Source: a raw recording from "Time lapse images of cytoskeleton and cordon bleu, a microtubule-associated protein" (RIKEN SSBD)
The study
The authors ask how microtubules affect condensate formation and actin assembly by the actin nucleator Cobl (cordon-bleu) at epithelial junctions, using cell recordings and purified-protein assays.

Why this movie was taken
It is one condition in a set of cell-free TIRF actin polymerization assays; others include actin alone, actin with D5 but no microtubules, and actin with full-length Cobl and microtubules. Here 1 µM rabbit muscle actin (20% Alexa Fluor 488-labelled, grey) is mixed as monomers with Cobl fragment D5 (residues 1001-1337, tandem WH2 domains; 100 nM inferred) and 8 µM taxol-stabilized microtubules. Only actin is imaged; D5 and microtubules are not visible. The glass carries inactivated (NEM) myosin to tether filaments; the buffer has 0.5% methylcellulose, at room temperature. Single panel, 91 frames, 10 s apart, 0 to 15 min; 0.16 µm per pixel, field 82 µm. The delay from mixing to the first frame is unknown. The file appears already background-subtracted (inferred) and is lightly smoothed, with one fixed contrast and no bleach or drift correction; brightness cannot be compared between movies.

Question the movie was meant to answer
How does actin assembly proceed over time when the D5 fragment and microtubules are both present?

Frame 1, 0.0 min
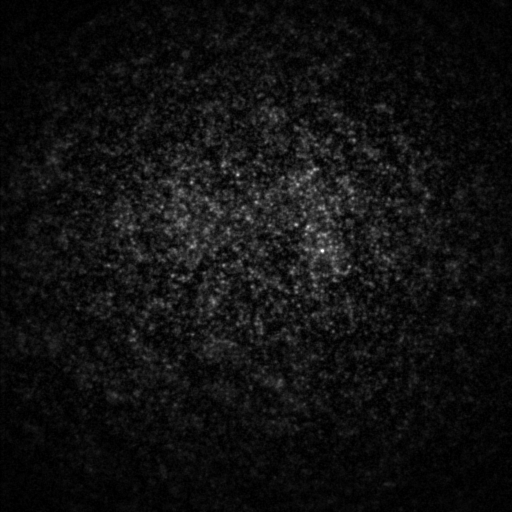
The system is purified actin deciding whether to become filaments. Monomers rarely start one unaided, because actin dimers and trimers fall apart before a stable nucleus forms. Once a nucleus exists, 1 µM actin is well above the barbed-end critical concentration (about 0.1 µM in other work), so it should elongate by roughly a micrometre or two per minute. D5 carries Cobl's tandem WH2 domains, each of which can bind an actin monomer. Holding several together can make nuclei, although WH2 repeats can also sequester monomers or sever filaments, depending on dose. Taxol-stabilized microtubules are present but unseen; they might concentrate D5, leave it unaffected, or inhibit it, and the movie tests the combined outcome. Inactivated myosin tethers filaments to the glass, while methylcellulose crowds them into the thin TIRF layer and can favour bundling.

At this moment the actin is still essentially unassembled: the field holds fine speckle and a few brighter points, with no clear linear filament even in the close-up. The speckle is probably monomers and small oligomers near the glass plus camera noise; the points could be nuclei, seeds or aggregates, and only growth will tell. The brighter centre probably reflects illumination. Since the mixing delay is unknown, this lag cannot be timed.

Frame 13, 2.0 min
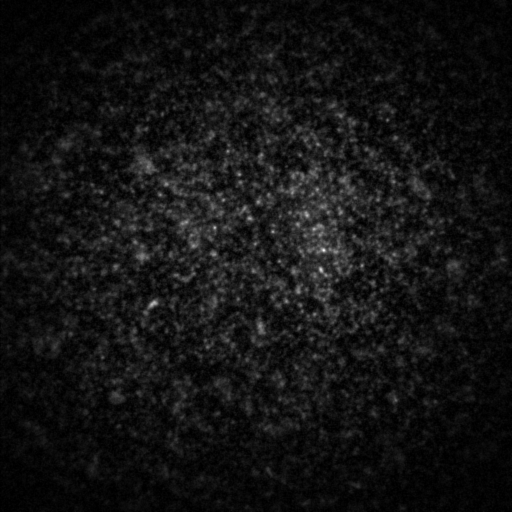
Actin is still mostly unassembled, but the first short filaments are reaching the glass. A bright speck below and left of the centre at 0.8 min and a rod of about 1.5 µm at 1.2 min are each gone 10 seconds later, as filaments from solution would be if they touched the surface without being caught. From 1.5 min a similar rod, about 1.5-2 µm long, stays near one place left of and below the centre and swings between two orientations by 2.0 min, so the myosin probably holds it at a single point. It is already near full length when it arrives and does not clearly lengthen, which favours assembly in solution followed by capture over nucleation on the glass. A small bundle or aggregate is also possible.

The brightest point from the start stays in place without growing a filament, so it is probably an inert aggregate or fixed debris rather than a productive nucleus. D5 has not produced a visible burst of filaments alongside microtubules, but filaments forming beyond the thin TIRF layer would be missed. Weak D5 activity, monomer sequestration, microtubule inhibition or simply poor capture could each give this slow start.

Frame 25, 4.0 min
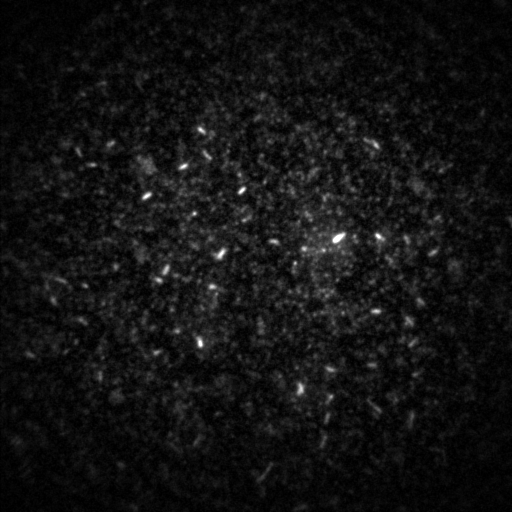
Actin has now moved out of its lag: short filaments, or small bundles, are collecting at the glass, going from a handful at 2.3-3.0 min to roughly forty or fifty by 4.0 min, with the steepest rise in the last 20-30 seconds. Most are only about 1.5-3 µm long, and many appear already at that length. They also often vanish or shift within 10 seconds, so they probably assemble in solution and then touch down, with weak tethering. The count therefore mixes nucleation with capture.

One rod left of and above the centre stays put from 3.3 to 4.0 min without clearly lengthening. Growth at the published barbed-end rate on inactivated myosin, about 1.5 µm per minute at 1 µM actin [PMC4375888], should have added about 1 µm, so elongation here is slow or blocked, though the interval is short. The brightest rods may be several filaments bundled by crowding.

The first loosely held rod had gone by 2.5 min, so early arrivals are not firmly held. D5 may be nucleating these filaments, but spontaneous assembly remains possible, and any microtubule effect is unresolved.

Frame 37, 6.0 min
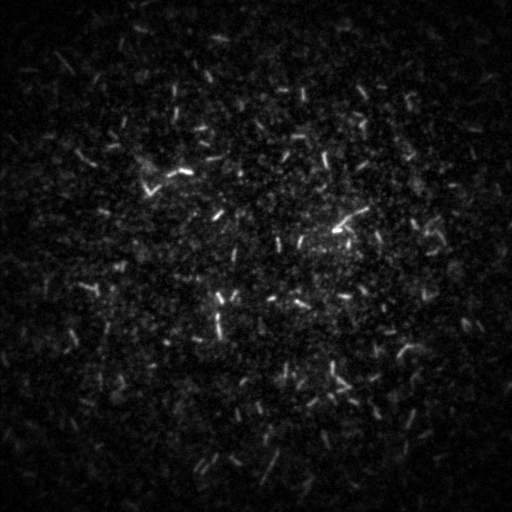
Actin assembly has shifted from mere appearance of filaments to accumulation and contact: visible rods rise from about forty to roughly a hundred, and from about 5 min neighbours start to meet. Left of and above the centre, short rods gather into a kinked chain about 10 µm long. Another cluster, below and left of the centre, joins and rearranges within 20 seconds. The sharp corners suggest separate stiff filaments touching or overlapping, not one filament bending. Crowding probably favours this; D5 or unseen microtubules could also contribute.

Most individual rods remain 2-3 µm long, and several near the centre hold position for 40 seconds without clear lengthening, so filaments are being retained better. One near the lower edge gains length in a step: it stays near 4 µm, with both ends in place, until 5.0 min, then its upper end advances almost 2 µm within 10 seconds, and by 6.0 min it is about 6 µm. Tip growth would add only about 0.25 µm in 10 seconds, so another filament probably joined it end to end, or a hidden part settled into the TIRF layer. Many short filaments suit continued nucleation, but do not separate D5 from spontaneous assembly.

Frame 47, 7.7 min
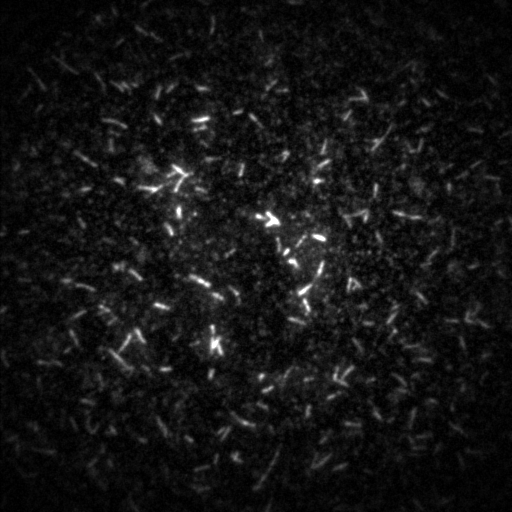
Actin keeps accumulating as many short filaments, but the joins between them are mostly loose and reversible. Visible rods rise from roughly a hundred to perhaps 150, most still about 2-4 µm long. The 10 µm chain left of and above the centre separated within 20 seconds, and a differently arranged cluster gathered nearby later, so weak contact under crowding explains it better than annealing. Angular clusters have just formed at and below the centre, and their brighter, thicker rods are probably small bundles.

Anchored filaments do grow, but slowly and from one end. The upright rod just above the centre has gone from about 1.8 µm at 4.3 min to 2.7 µm by 7.3 min, mostly by advance of its upper end, which is probably its barbed end. A rod toward the left edge adds a similar amount at one end. These gains of about 0.3 µm per minute show that monomer is still available, yet they fall well below the 1.5 µm per minute expected for a free barbed end. D5 binding monomers or ends, or surface contact, could slow them. The long filament near the lower edge holds near 6 µm until about 6.7 min; its later changes in outline include contacts at its ends, so they do not measure growth. More short filaments suggest continuing nucleation, although capture still contributes and the microtubules' role remains hidden.

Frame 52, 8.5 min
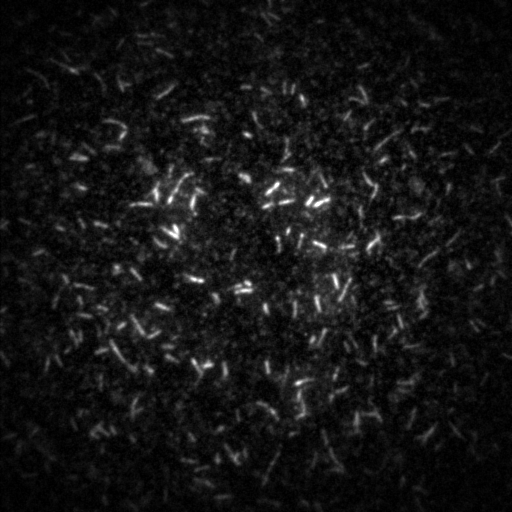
The actin population remains mostly short filaments, and their contacts keep turning over rather than maturing into a network. The bright V-shaped bundle near the centre changes shape, then has given way to separate rods by 8.3-8.5 min. The star-like cluster below and left of the centre is gone within 10 seconds. The gathering above and left of the centre persists, but its members keep rearranging. Crowding and weak tethering probably let filaments meet and part, with no evidence here of a stable crosslink from D5 or hidden microtubules.

Visible rods still increase modestly, so nucleation or capture continues. Two rods near and left of the centre stay anchored for 50 seconds with no obvious lengthening, although free barbed ends should add roughly 1 µm. The one near the centre has been creeping outward at its upper end for minutes, so slow addition fits it better than a complete block; D5 or surface contact could be responsible. The long filament near the lower edge stays near 6 µm apart from brief contacts at its ends, so it too is not elongating freely.

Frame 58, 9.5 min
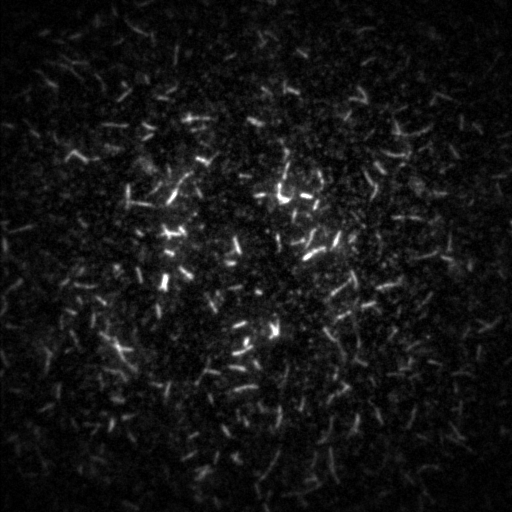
Actin filaments are still colliding and parting faster than they grow. Left of the centre, several rods pack into a bright, compact knot by 9.0 min and have opened into separate pieces by 9.5 min. Above and right of the centre, a zigzag of rods forms around 9.0-9.2 min, then breaks into a different arrangement. Such rapid reversals again fit crowding and weak tethering, and give no sign of lasting crosslinks.

Not every contact is brief, however. A V-shaped pair toward the upper right keeps its form for the whole minute; myosin probably pins both partners.

The upright rod just above the centre is now about 3 µm long. It gains only about 0.2 µm in this minute, again at its upper end while the lower end stays fixed, so growth is slow but not stopped. The lower-edge filament still does not lengthen. Slow ends or a falling monomer pool could explain this. Visible filament number changes little, and D5 and microtubule contributions remain unresolved.

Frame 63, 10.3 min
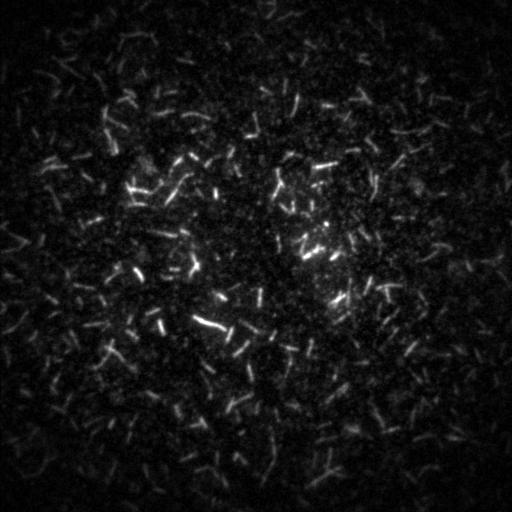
Actin is still being rearranged more by contact than by growth. The clearest case lies just left of and below the centre: a rod about 3 µm long becomes a bright, slightly kinked rod of about 6 µm between 10.2 and 10.3 min. Tip growth would add only about 0.25 µm in 10 seconds, so two rods probably met end to end or partly overlapped. Annealing is possible here, but only persistence would favour it over weak contact. Near the lower edge, a short piece also docks on the upper end of the long filament by 9.7-9.8 min and is still there at 10.3 min.

Other contacts remain short-lived. The compact assembly left of the centre disperses by 9.8 min, and a new bright knot right of and below the centre appears at 10.2 min and has already begun to thin. The lower-left star opens into a forked pair that lasts at least 20 seconds.

The upright rod just above the centre reaches about 3.4 µm, having gained roughly 1.5 µm in six minutes from its upper end alone. That pattern fits slow addition at one end, probably the barbed end, rather than a capped filament. Visible filament number shows no clear jump, leaving D5's and the microtubules' effects unresolved.

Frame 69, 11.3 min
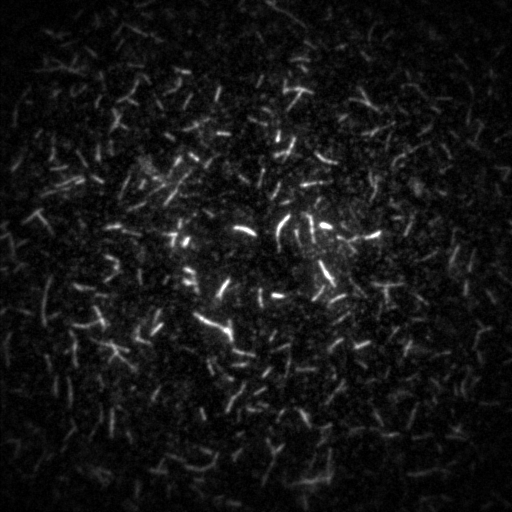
Actin filaments are still building longer structures mainly by joining, and one join has now lasted. The kinked 6 µm rod left of and below the centre keeps its main span for the whole minute. By 10.5 min its right end also meets a smaller rod, making a sharp elbow. This persistence moves annealing or firmly pinned overlap ahead of weak passing contact, though the elbow looks more like touching filaments than one continuous filament.

A second case is the anchored upright rod just right of and above the centre, which has crept to a little over 3 µm by 11.0 min. A brighter rod then docks at its upper, slowly growing end by 11.2 min, making a hooked assembly far too quickly for tip growth.

Another anchored rod just below the centre stays about 3 µm throughout, so some ends are slow or blocked. Bright short rods nearby keep shifting, as weakly tethered small bundles would, and the cluster right of the centre forms and opens repeatedly. Neither behaviour separates D5 from the hidden microtubules.

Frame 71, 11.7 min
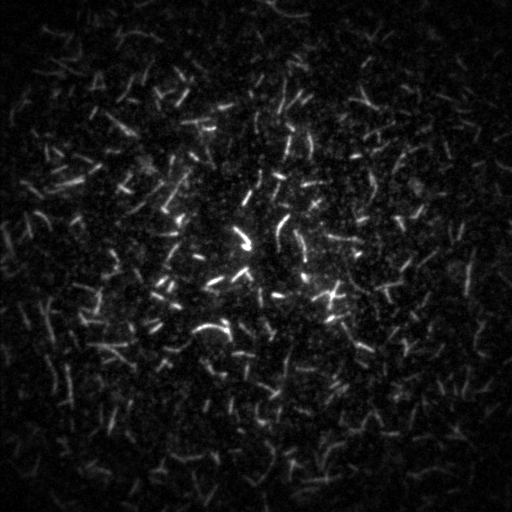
Actin remains in a rearranging phase, and the persistent 6 µm structure left of and below the centre now reveals how it is held. Its elbow stays in place while its left end swings about 3 µm in 20 seconds, and by 11.7 min the formerly kinked span bows smoothly without parting. It therefore behaves as one flexible unit tethered mainly near the elbow. This modestly favours annealing or side-by-side overlap, and corrects my suggestion that the overlap was firmly pinned along its length. Thermal motion could supply the bend.

The hooked assembly right of and above the centre also keeps its form, so some contacts last at least 30 seconds. Others remain fluid: rods right of and below the centre have gathered into a star by 11.7 min.

The anchored 3 µm rod below the centre still does not visibly lengthen, and filament number shows no clear jump. Slow net growth persists, but its cause, including any D5 or microtubule role, is unresolved.

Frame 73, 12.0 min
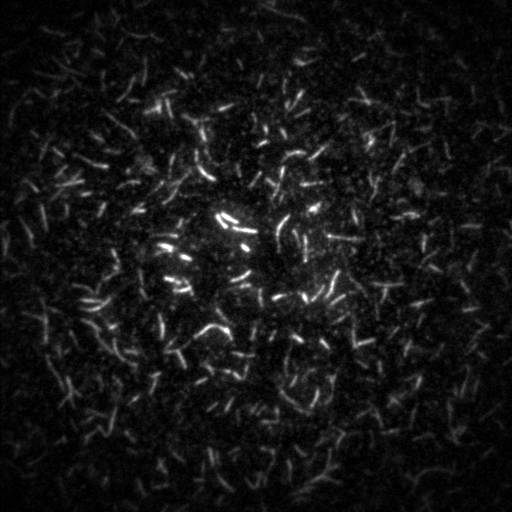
Actin contacts are still forming and parting while filament ends barely advance. The star right of and below the centre comes apart within 20 seconds, so it was a brief encounter. Just left of and above the centre, the bright bent assembly opens into separate rods; by 12.0 min three lie close together without merging. Crowding probably gathers these small bundles, with no sign of a stable crosslink.

The 6 µm structure instead keeps its span intact while straightening and then arching more sharply, its elbow still anchored. This supports one mechanically continuous unit, annealed or laterally overlapped, although the small rod at the elbow seems to have left. The hooked assembly just right of the centre also stays as one curved rod of about 5-6 µm with a fixed lower end.

Beside it, a curved line of about 5 µm resolves into two pieces at 12.0 min. The same two filaments, one of them a long-anchored rod, already lay apart at 11.5 min, so they briefly lined up and separated again. Contact explains this without any severing by D5.

The anchored 3 µm rod below the centre again shows no growth, and filament number changes little.

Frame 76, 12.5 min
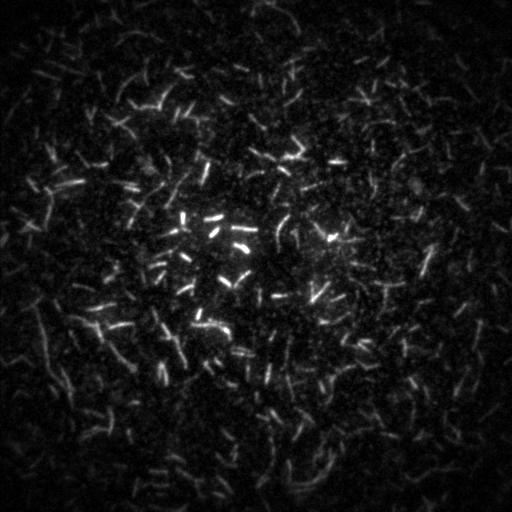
Actin filaments are now lengthening the larger structures mostly by linking up, and a few links outlast the passing contacts. Near the left edge, below mid-height, two separate spans come into line as an apparently continuous, gently curved structure about 17 µm long, recognisable by 12.3 min and still there at 12.5 min. Below and left of the centre, two shorter rods meet to make a sinuous 9-10 µm chain within 10 seconds. Tip growth cannot supply that length. The second chain shows an offset at its joint by 12.5 min, suggesting overlap or touching ends more than annealing.

The 6 µm structure stays anchored at its elbow, and a thinner filament that had drifted above it now lies alongside. Side-by-side packing under crowding is therefore possible here.

Left of the centre, a bright ring and a chain of short bundles both fall apart in 10 seconds. The curved rod right of centre and the anchored rod below it do not lengthen. D5 and microtubule roles remain unresolved.

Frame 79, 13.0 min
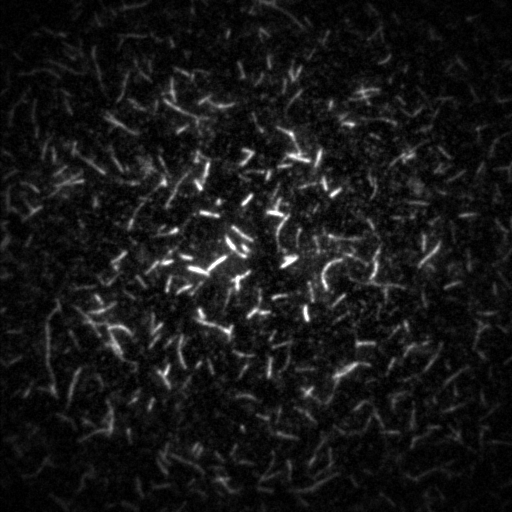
Actin filaments are still exchanging partners faster than they lengthen, and this interval separates weak contacts from durable ones. The sinuous 9-10 µm chain below and left of the centre fell apart within 10 seconds, so its members were only touching or overlapping. Near the left edge, the long structure lost alignment with its lower piece, but a span of about 15 µm stayed together while shifting and bowing, as an annealed or firmly overlapped filament would. The 6 µm structure also kept its span, with a short rod now meeting its left end.

Right of the centre, a bright short rod meets the fixed curved rod near its lower half at 12.7 min, then touches progressively nearer its top by 13.0 min. That moving contact suggests crowding-driven sliding or re-docking rather than a fixed crosslink or branch. Near the centre, three bundles align by 12.8 min without merging.

The anchored rod below the centre still shows no clear growth, so slow or blocked ends remain plausible; D5 and microtubule roles remain unresolved.

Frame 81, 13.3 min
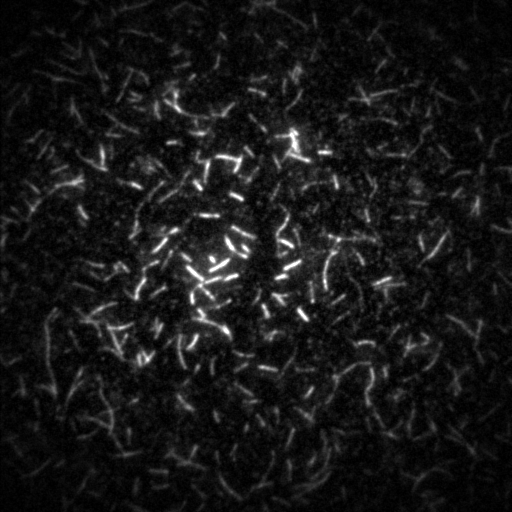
Actin filaments are still exchanging partners without visible tip growth, and one contact has now reversed. Just right of the centre, the bright short rod that had moved to the top of the fixed curved rod, or a similar one, lies against its lower half by 13.3 min. This back-and-forth favours undirected re-docking under crowding over steady sliding or a fixed branch.

Left of the centre, rods pack into a thick bright clump at 13.2 min and open into an X-like group 10 seconds later. The three aligned bundles beside it stay in place unmerged, so each is probably tethered separately.

Farther right, an arched filament pivots near its lower end and straightens until its free end meets another filament. Toward the lower right, rods link into a bent chain nearly 20 µm long within 20 seconds, too fast for elongation; only persistence would favour annealing. The 6 µm structure still holds together. D5 and microtubule roles remain unresolved.

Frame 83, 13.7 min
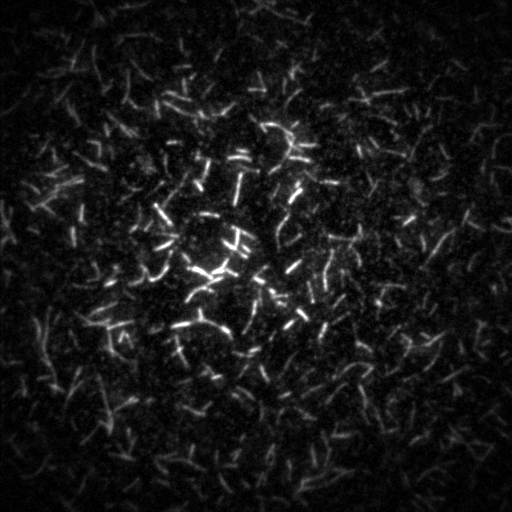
Actin is still reshuffling rather than growing, and several contacts I flagged have now been tested. The nearly 20 µm bent chain toward the lower right breaks by 13.5 min into an arch and a separate filament, so it was touching ends, not annealing. The arched filament right of the centre also lets go of its partner, and the bright rod leaves the fixed curved rod, again as undirected encounters would.

The 6 µm structure keeps its span, and by 13.7 min a bright rod, possibly one lying just beneath it earlier, docks in line at its left end. Together they reach nearly 10 µm, with a short stub at the junction that is probably contact, not a true branch. Near the left edge, the long structure's upper part forks, suggesting side-by-side filaments rather than one annealed filament. Above the centre, a bright knot opens into an arc of about 12 µm.

The anchored rod below the centre still does not lengthen. D5 and microtubule roles remain unresolved.

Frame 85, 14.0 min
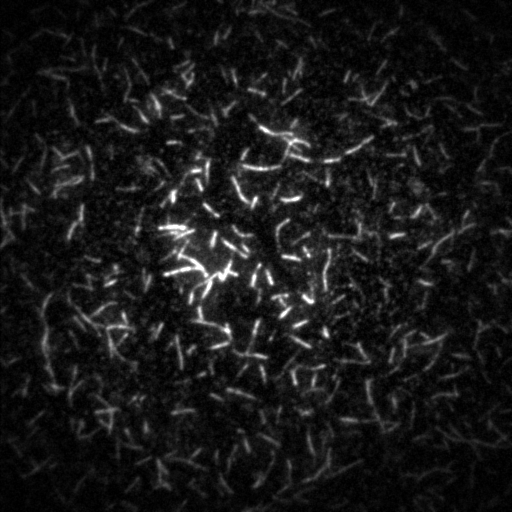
Actin is still changing partners much faster than it grows. The bright rod docked to the left end of the 6 µm structure has left by 13.8 min, so that extension was only contact. The span itself survives, and by 14.0 min another short rod lies below its elbow. Near the left edge, the forked structure looks like a single line of about 16 µm again by 14.0 min. Two side-by-side filaments may have closed together, though one could have drifted away.

Above the centre, the arc opens and several rods line up into a curved chain of about 14 µm within 10 seconds. Dim gaps between its pieces suggest neighbouring bundles rather than one annealed filament.

Just right of the centre, two curved filaments keep their lower ends in place while their upper parts straighten and bend again, as thermal motion of partly tethered filaments would produce. Neither clearly lengthens, so slow or blocked ends remain plausible. D5 and microtubule roles remain unresolved.

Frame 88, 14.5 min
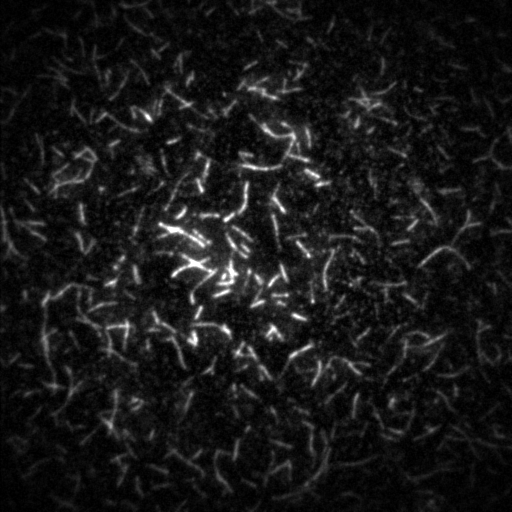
The actin filaments remain mostly short pieces that meet and part, with no clear tip growth or jump in number, but one larger assembly is now holding. The chain above the centre loses its right-hand members by 14.2 min, so those were only touching. Its left-hand arc, about 7-8 µm long, stays in place, and with the filaments above and right of it forms a branched-looking group that keeps its layout for half a minute. Several tethered or overlapping filaments could hold such a group without true branches. Left of the centre, bundles pack into bright clumps by 14.3 min and open into crossed rods 10 seconds later, so crowding gathers them without locking them together.

Just right of the centre, the curved filament straightens, briefly lines up with brighter rods at both ends, then loses the lower one while staying about 5 µm long. Bending and contact, not elongation, therefore explain its changing outline. Farther right, the arched filament bends over again about a fixed lower end.

The 6 µm structure survives intact. Near the left edge, the main span of about 15 µm persists, but its new sharp upper corner probably marks another touching filament. D5 and microtubule roles remain unresolved.

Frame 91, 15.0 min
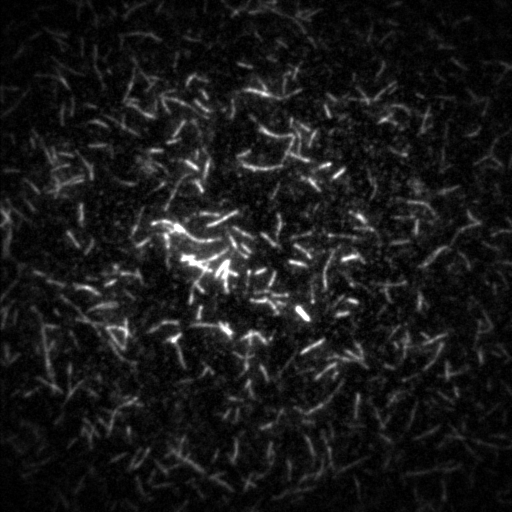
By the end of the recording, the actin is a dense population of mostly 2-4 µm filaments and small bundles. The visible filament length has roughly doubled since 8.5 min while the number of separate pieces rose by only about a third, so later accumulation adds longer and joined structures as well as new arrivals. Within the last half minute, regrouping outpaces any tip growth. Left of the centre, short thick rods pack side by side by 14.7 min and still hold much of that arrangement at 15.0 min, longer than earlier clumps there. Methylcellulose alone bundles actin above about 0.2-0.3% in other work [PMC2443286], so no specific crosslinker is needed. Below and right of the centre, an unusually bright rod of about 3 µm appears in the last 10 seconds, more like an arriving bundle than new elongation. The three aligned bundles beside the centre remain unmerged.

The 6 µm structure survives, with a bright rod at its right end, and the branched-looking group above the centre still keeps its layout. The left-edge span also persists but has lost its upper corner, as expected of a touching filament.

Continued accumulation argues against full exhaustion of monomer. Many short filaments are compatible with D5 nucleation plus slowed ends or severing, but spontaneous assembly remains possible. Only the companion conditions can isolate the D5 and microtubule effects.

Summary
Purified actin must form a nucleus before it can elongate. D5's tandem WH2 domains could gather monomers into nuclei, or could sequester them or sever filaments. Actin was essentially unassembled at 0 min, with fleeting short rods from about 1 min and the first loosely held one at 1.5-2.0 min. Short rods then collected at the glass, rising to roughly fifty by 4.0 min, a hundred by 6.0 min and 150 by 7.7 min. Many appeared already 1.5-3 µm long, so capture from solution probably contributed.

Anchored filaments grew slowly: several gained about 0.2-0.5 µm per minute, mostly at one end, and others did not grow. Larger gains came in steps, when filaments probably joined. From 8.5 to 15 min the number of pieces rose by only about a third, but total visible filament length roughly doubled. Most long chains broke within tens of seconds. Some joins lasted: a 6 µm structure from 10.3 min and a hooked rod from 11.2 min, both to the end, and a branched-looking group above the centre for the last minute.

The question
With D5 and microtubules together, actin assembles after a visible lag. Filament number rises fastest from about 3 to 8 min, while visible polymer keeps accumulating at a rate that falls only modestly, giving many short filaments, small bundles and some longer structures. The frames at 0, 4.0, 7.7, 11.7 and 15.0 min show this course.

The companion movies help, with one movie per treatment and two of actin alone. At 15 min this field holds roughly 220-270 separate pieces with a median length near 3.5 µm. Actin alone gives only about 40 and 80, but longer, near 5-6 µm. D5 without microtubules gives nearly 290 pieces of similar length to those here, and its course is similar. Full-length Cobl with microtubules already has about a hundred at 2 min, when this movie has fewer than ten, and ends as a dense mesh. D5 therefore probably raises filament number, by nucleation or severing, and microtubules have no large visible effect on it. The modest deficit against D5 alone is smaller than the difference between the two actin-alone movies. Unknown mixing delays and surface capture prevent a firmer conclusion; replicate counts and elongation rates would settle it.

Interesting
1. Anchored filaments elongated at only about 0.2-0.5 µm per minute, mostly at one end, against about 1.5 µm per minute expected for 1 µM actin on inactivated myosin [PMC4375888]. D5 may bind monomers or barbed ends, or the surface may interfere; continued accumulation argues against full monomer depletion. Confidence is moderate for slow growth, low for its cause. Kymographs across a D5 dose series, with actin alone on the same surface, would test it.

2. Filaments regrouped constantly here and with D5 alone, but mostly stayed fixed in actin alone, although all conditions nominally share methylcellulose and inactivated myosin. Short filaments may simply meet fewer tethers, or D5 may weaken their attachment. Microtubules are not needed for the motion. Confidence is moderate for the difference, low for its cause. Tracking filaments of matched length would help.

3. The bright, thick rods near the centre may be bundles, since methylcellulose above about 0.2-0.3% bundles actin without a crosslinker [PMC2443286]. Yet anchored filaments dim over minutes, probably by bleaching, so a fresh arrival can look brighter without being thicker, and central illumination adds to this. Confidence in bundling is low to moderate. Intensity calibrated to single filaments would test it.

